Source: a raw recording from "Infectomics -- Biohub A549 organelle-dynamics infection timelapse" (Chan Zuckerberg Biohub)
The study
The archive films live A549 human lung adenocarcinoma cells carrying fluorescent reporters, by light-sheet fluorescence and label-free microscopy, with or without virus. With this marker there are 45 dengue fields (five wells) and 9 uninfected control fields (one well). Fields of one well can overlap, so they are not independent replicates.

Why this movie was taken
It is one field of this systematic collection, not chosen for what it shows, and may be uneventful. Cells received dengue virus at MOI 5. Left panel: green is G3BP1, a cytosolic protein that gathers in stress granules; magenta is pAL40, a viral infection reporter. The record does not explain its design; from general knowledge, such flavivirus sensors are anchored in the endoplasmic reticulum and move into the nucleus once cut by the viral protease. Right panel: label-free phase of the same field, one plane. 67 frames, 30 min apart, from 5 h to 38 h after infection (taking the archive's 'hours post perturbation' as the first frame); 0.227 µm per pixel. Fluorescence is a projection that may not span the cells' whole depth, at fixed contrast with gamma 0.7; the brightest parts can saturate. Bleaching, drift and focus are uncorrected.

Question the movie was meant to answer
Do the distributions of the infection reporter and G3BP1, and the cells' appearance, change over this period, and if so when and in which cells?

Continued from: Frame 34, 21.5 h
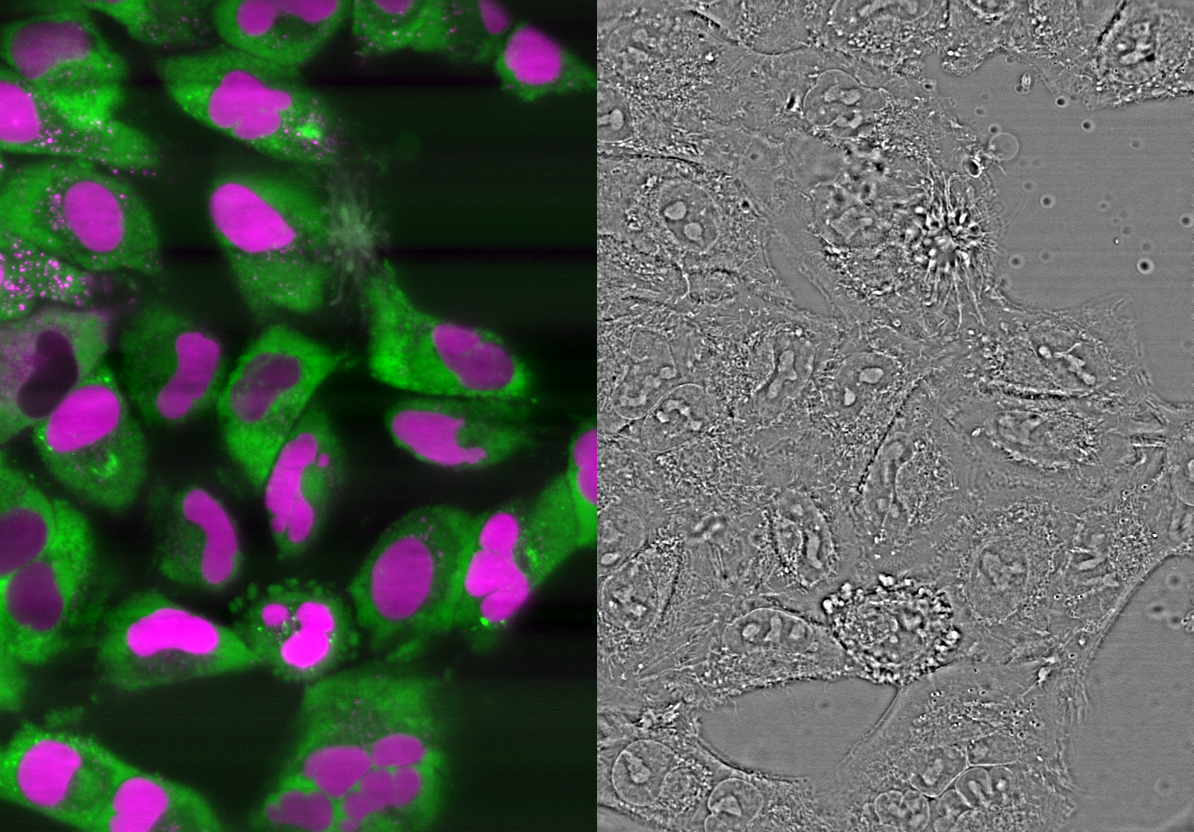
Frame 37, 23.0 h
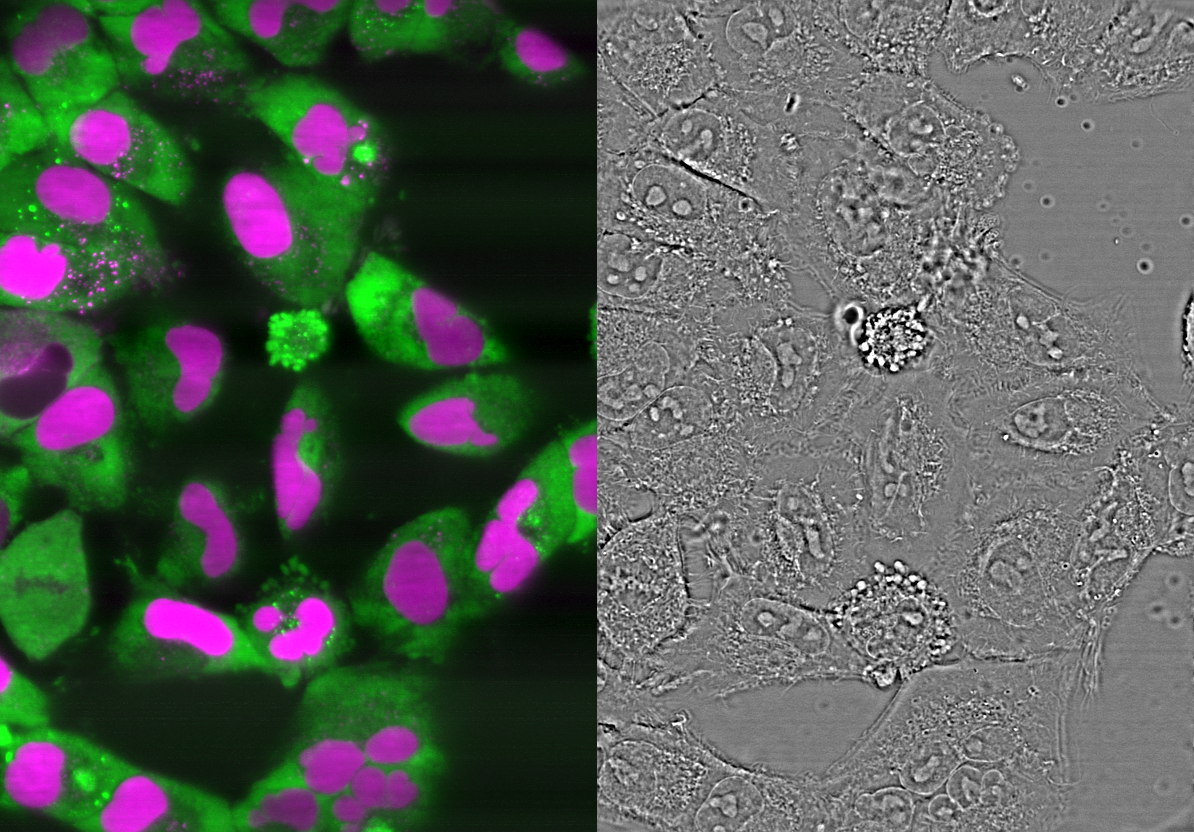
The first cell to form stress-granule-like condensates is also the next to collapse, and its nucleus was one of the dimmer ones. This central first responder went through two waves of G3BP1 puncta, at 14.5-17.5 h and about 20.0 h, and is still spread with diffuse G3BP1 at 22.0 h. By 22.5 h it is a ball of G3BP1-filled blebs without a recognizable pAL40 nucleus, and by 23.0 h it has shrunk further, with no daughters. That suggests apoptosis, some two hours after its last granules dispersed, so clearing them did not mean lasting recovery. Death also does not require strong nuclear pAL40; low reporter expression or signals from infected neighbours could explain this.

G3BP1 condensation keeps recurring locally. Puncta appear in a left-hand cell and a bottom-left cell at 22.0 h and persist, while those below the dark nucleus fade. Beside the lobed upper nucleus, a diffuse patch compacts into one round body, perhaps an aggregate rather than a typical stress granule.

The cycle still runs: a left-edge cell with modest nuclear pAL40 loses its nuclear boundary by 23.0 h, and a dark band excluding G3BP1 resembles a metaphase plate. The lower blebbing cell remains unresolved.

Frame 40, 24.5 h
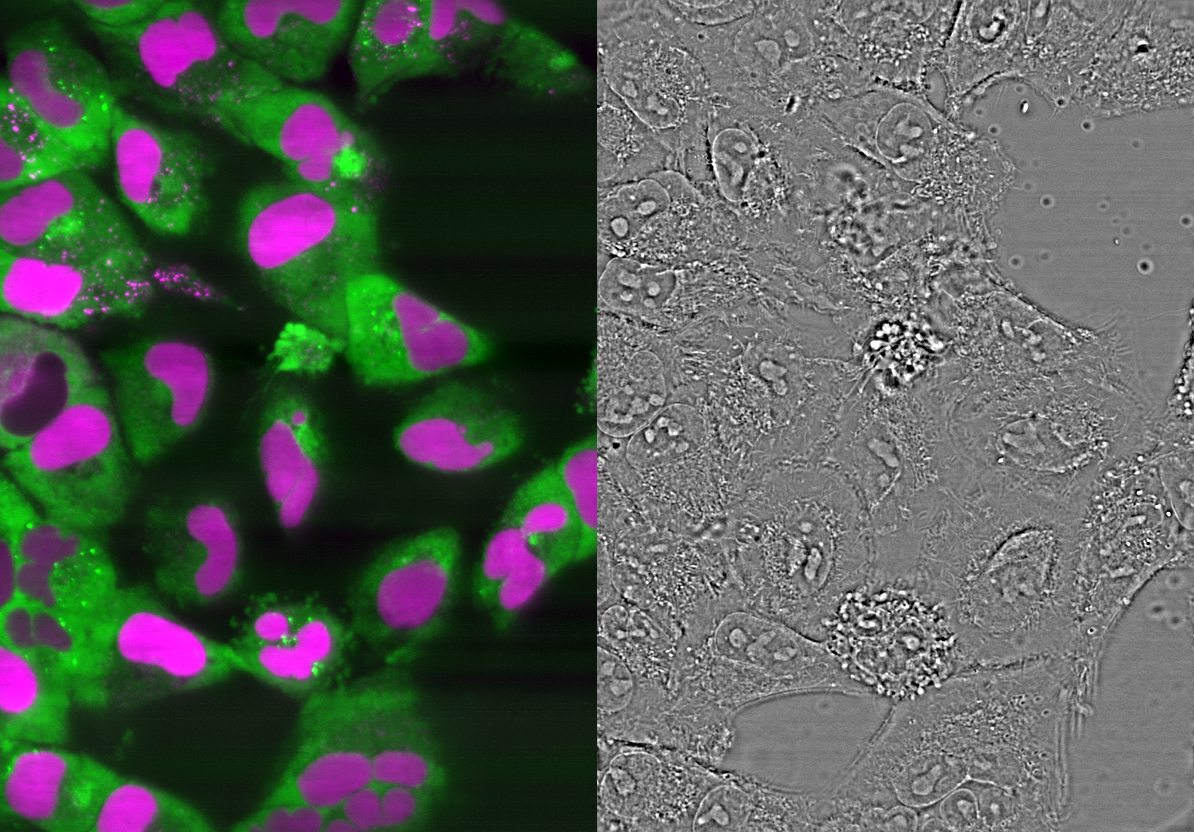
The left-edge cell completes mitosis, so the dark band was indeed a metaphase plate. Two daughters are present by 23.5 h, and their nuclei recover modest pAL40 as they respread. Both nuclei become lobed, one apparently split into adjoining parts; chromosome missegregation or uneven envelope reassembly could explain this. The upper daughter gains small cytoplasmic G3BP1 puncta by 24.0 h, clearer at 24.5 h, suggesting renewed translational stress after division, although its flattening also makes puncta easier to see.

G3BP1 condensation stays local and dynamic. The cell beside the collapsed central one forms discrete bodies at 23.5–24.0 h that are fewer and nearer the nucleus by 24.5 h, while those in the bottom-left cell fade. The round body beside the lobed upper nucleus spreads into a larger, irregular patch, weakening my suggestion of a compact, stable aggregate.

The central cell remains shrunken without respreading, supporting death. The lower cell still blebs around separate pAL40 bodies, and the dark nucleus still excludes reporter.

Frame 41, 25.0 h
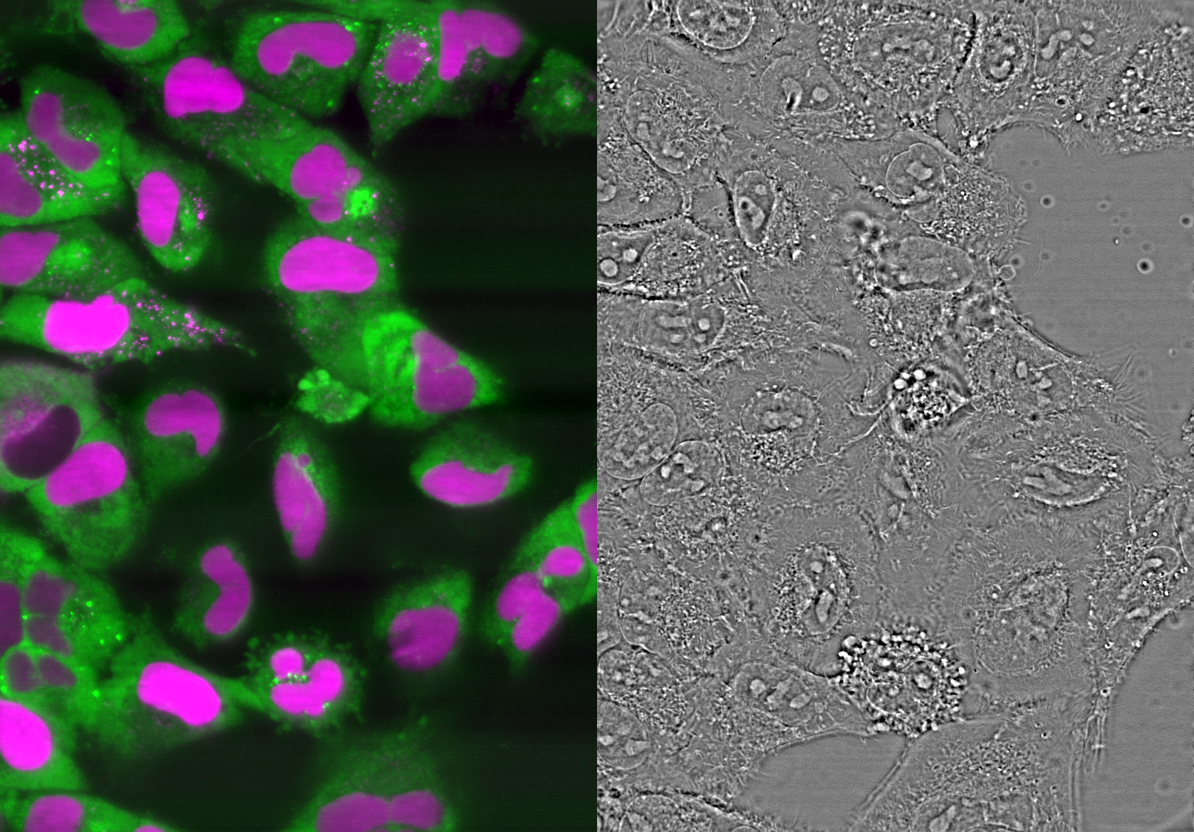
Translational stress appears to ease in one cell while persisting in another. The cell beside the collapsed central one loses the discrete G3BP1 bodies still near its nucleus at 24.5 h; by 25.0 h its cytoplasm is bright but diffuse and streaked, with no obvious change in nuclear pAL40. G3BP1 has probably returned to the cytosol, though a focus change could hide a few small granules. Puncta remain in the upper daughter of the recent left-edge division, about 1.5 h after mitosis, so their persistence favours condensation over an effect of flattening alone. A G3BP1-containing cleft now crosses that daughter's lobed nucleus, supporting a deeply indented or fragmented nucleus.

The central corpse remains compact with a few swollen blebs, and the lower cell still blebs around separate pAL40 bodies, with G3BP1 beads in the cleft between them. The dark nucleus still excludes reporter. No new division or death is evident; the cells' common displacement is stage movement, not migration.

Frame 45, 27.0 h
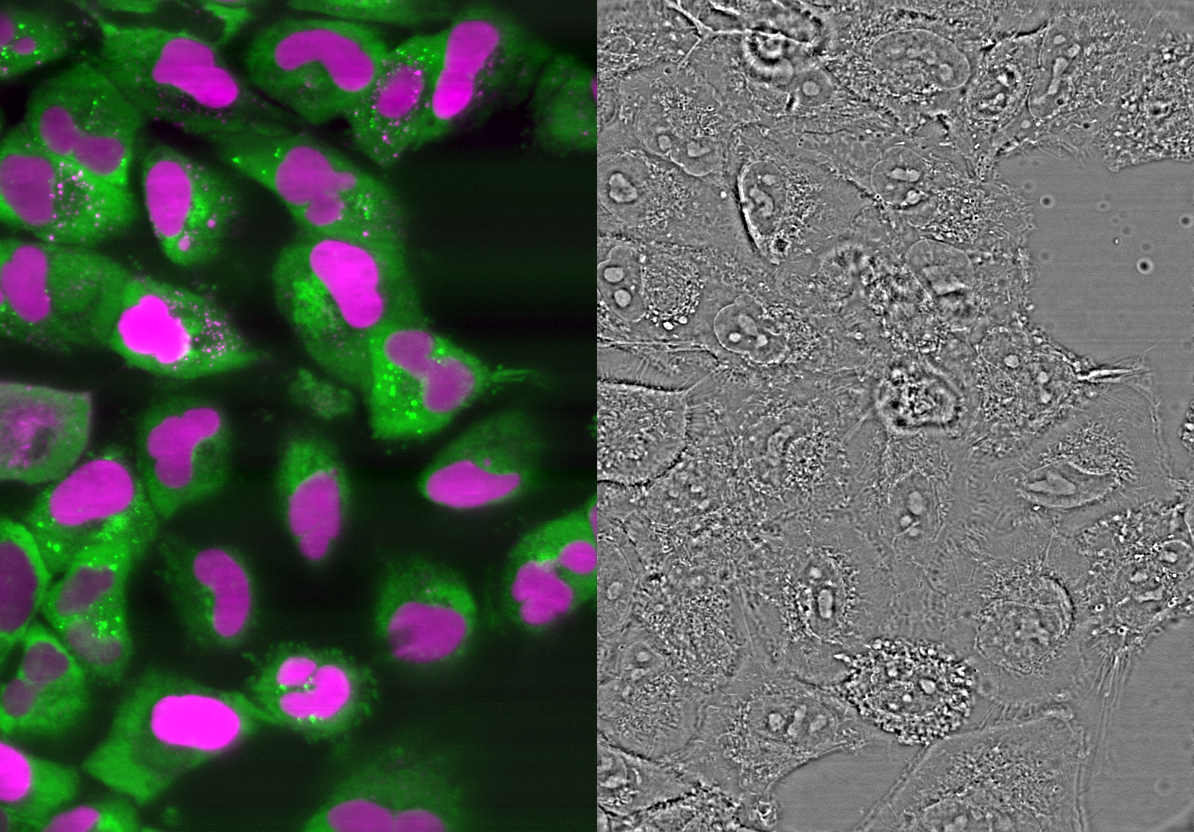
Stress granules now return in a cell that had just cleared them. The cell beside the collapsed central one, diffuse at 25.0 h, regains fine G3BP1 puncta by 25.5 h and larger, discrete bodies from 26.0 h; the easing I described was only a brief trough. The cell below the dark nucleus, which had puncta at 21.0 h, also regains them at 26.5–27.0 h. These repeats fit oscillating translational arrest, perhaps from competition between PKR signalling and its feedback phosphatase, though nothing here tests that. The G3BP1 patch by the lobed upper nucleus has broken into small puncta, so it was dynamic.

The pAL40-excluding cell has probably entered mitosis. Reporter streaks indent its nucleus by 26.0–26.5 h; by 27.0 h the dark nucleus is gone, central pAL40 haze replaces it, and the cell margin has retracted.

At the upper edge, a flat cell contracts from 25.5 h into a dense, irregular body with dimmer pAL40. Death is likely, but the edge hides its outcome. The lower cell still blebs.

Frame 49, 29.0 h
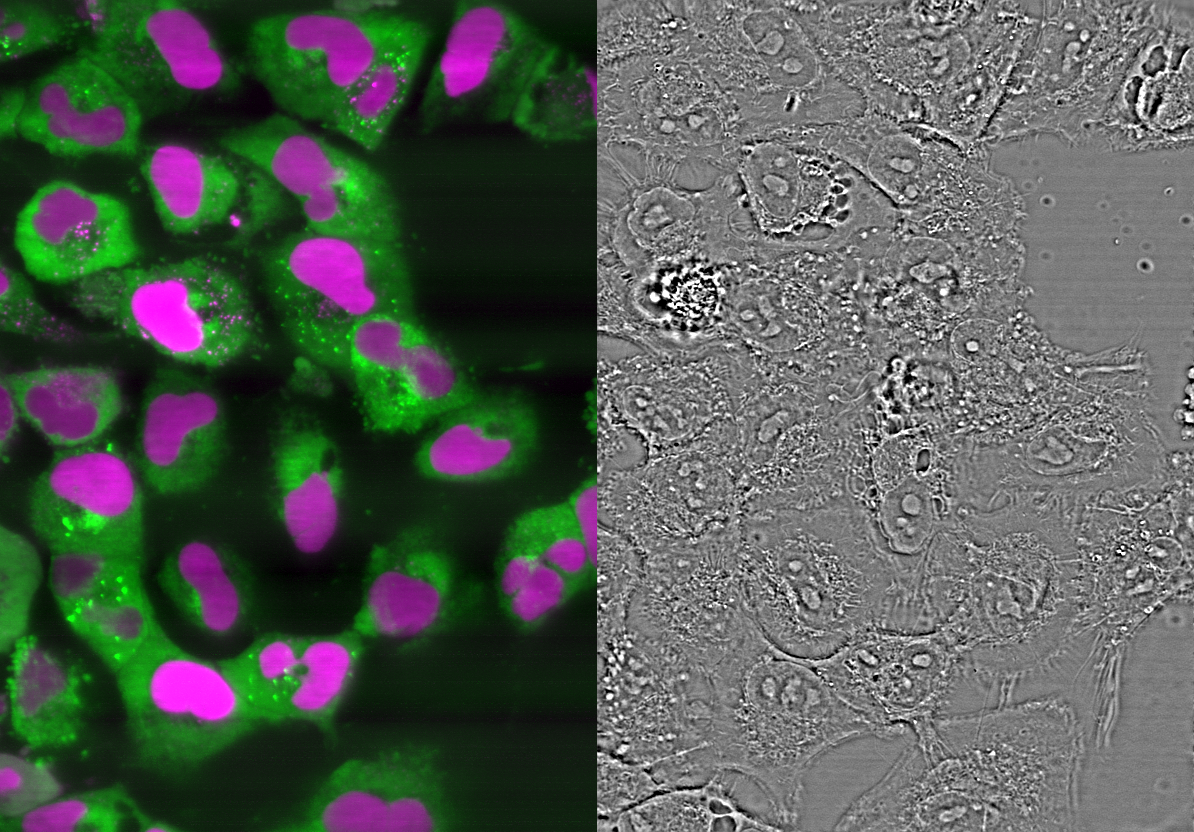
The cell I had called probably apoptotic recovers, so prolonged blebbing and a fragmented nucleus did not mean death. The lower cell still blebs at 28.0 h, but by 28.5 h it has respread as a smooth sheet with distinct pAL40-positive nuclear bodies and visible nucleoli. This suggests that sustained cortical contractility relaxed. It also has G3BP1 puncta around the nuclear cleft at 29.0 h.

The pAL40-excluding cell did divide: two rounded daughters appear by 27.5 h, with nuclei still largely dark. In the daughter that stays in view, nuclear reporter at 28.0 h is only about one and a half times the pre-division level, then rises to more than twice it by 29.0 h. Division therefore added little, and the continuing climb points to cleavage that began late in this cell.

A left-edge cell with largely diffuse G3BP1 probably dies: between 28.0 and 28.5 h it becomes a dense, blebbed mass, losing its recognizable nucleus and most G3BP1 signal. The cell above it contracts and loses its visible puncta, though thickening could hide some.

Large fluid-filled vacuoles now appear in several cells, including one excluding G3BP1 beside the elongated central nucleus. Membrane stress or macropinocytosis could produce them. Stress-granule-like puncta persist elsewhere.

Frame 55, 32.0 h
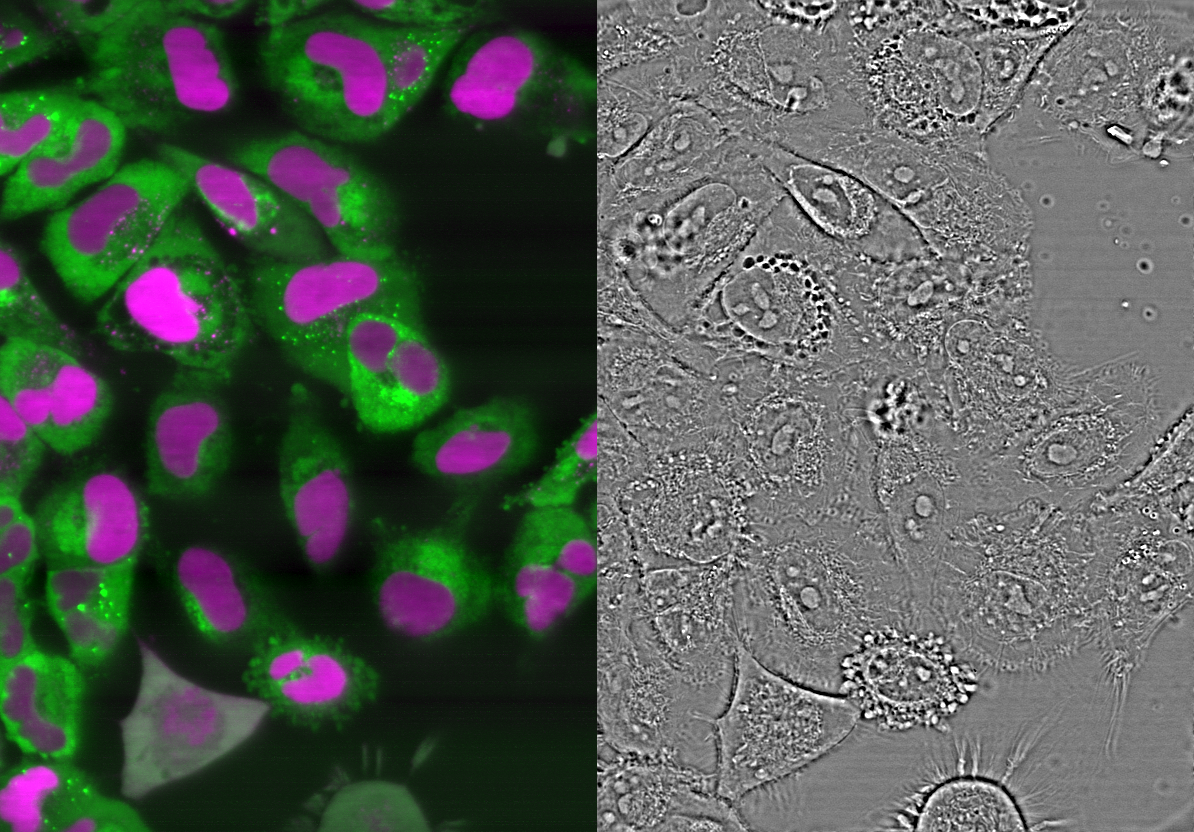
Dengue-exposed cells with strong nuclear pAL40 are still entering mitosis. The bottom-edge cell has two adjoining bright nuclear bodies at 31.0 h but is smoothly rounded on retraction fibres, with reporter throughout, by 31.5 h. In the lower cluster, the very bright nucleus is intact at 31.5 h; by 32.0 h pAL40 fills its contracted cytoplasm and nucleoli are no longer evident. Envelope breakdown probably released soluble reporter in both, though rupture before death remains possible in the angular second cell. A left-edge cell, rounded at 29.0 h, has divided by 30.5 h.

Nuclear pAL40 rises steadily in a left-hand lobed nucleus, about two and a half times brighter at 32.0 h than at 29.0 h. This cell is a daughter of the one that excluded reporter until 27 h, and it has not divided again, so its filling fits ongoing cleavage rather than mixing at mitosis. A late or secondary infection would explain why it lagged its neighbours.

The lower cell's recovery was only temporary: it blebs again from 29.5 h, keeping its nuclear bodies, so contractility recurs without committing it to death.

Vacuolation is also reversible: the central vacuole is gone by 30.0 h, while a ring of vacuoles forms around the brightest upper nucleus. G3BP1 bodies fade in one left-hand cell but persist in the neighbour below.

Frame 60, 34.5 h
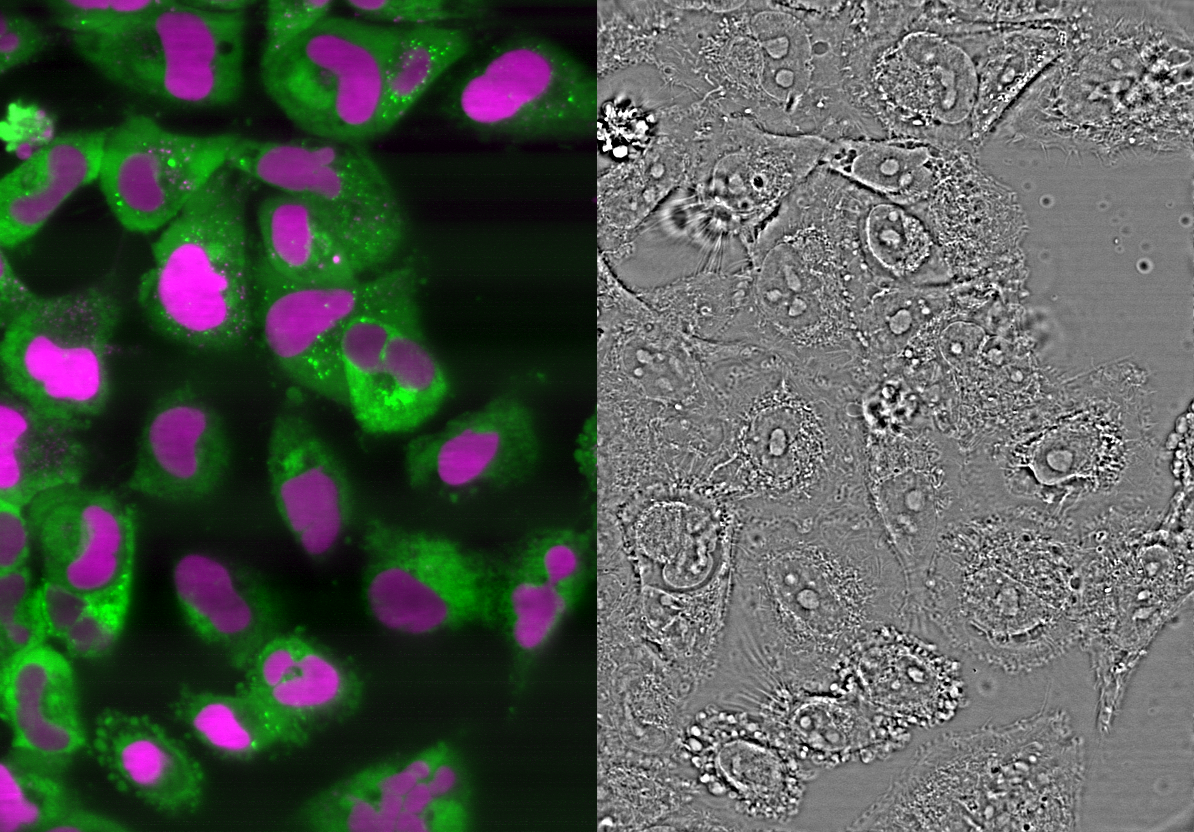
Strongly pAL40-positive cells can still complete mitosis, but one may fail to divide. The angular cell in the lower cluster was mitotic rather than rupturing: it pinches in two at 32.5 h, and both daughters have bright nuclei by 33.0 h, too fast for new cleavage and so probably reimport of soluble reporter. Both daughters then bleb, one strongly, beside the older blebbing cell. The bottom-edge cell instead stays rounded from 31.5 to 33.0 h and respreads by 33.5 h with no visible partner and a cluster of nuclear lobes by 34.5 h. It already had adjoining nuclear bodies before it rounded, so the lobes are not by themselves a sign of a new failure. A long mitosis in a multinucleate cell, ending in slippage or failed cytokinesis, could explain it, though the edge could hide a daughter.

In the upper left, coarse G3BP1 puncta appear by 32.5–33.0 h in a left-edge cell and its neighbour. The left-edge cell collapses between 34.0 and 34.5 h into a G3BP1-bright, blebbed mass, probably dying; its neighbour survives with fewer granules.

Vacuoles remain reversible: the ring around the brightest nucleus clears by 33.0 h, while those in two upper-edge cells peak near 33.0 h and largely clear by 34.5 h.

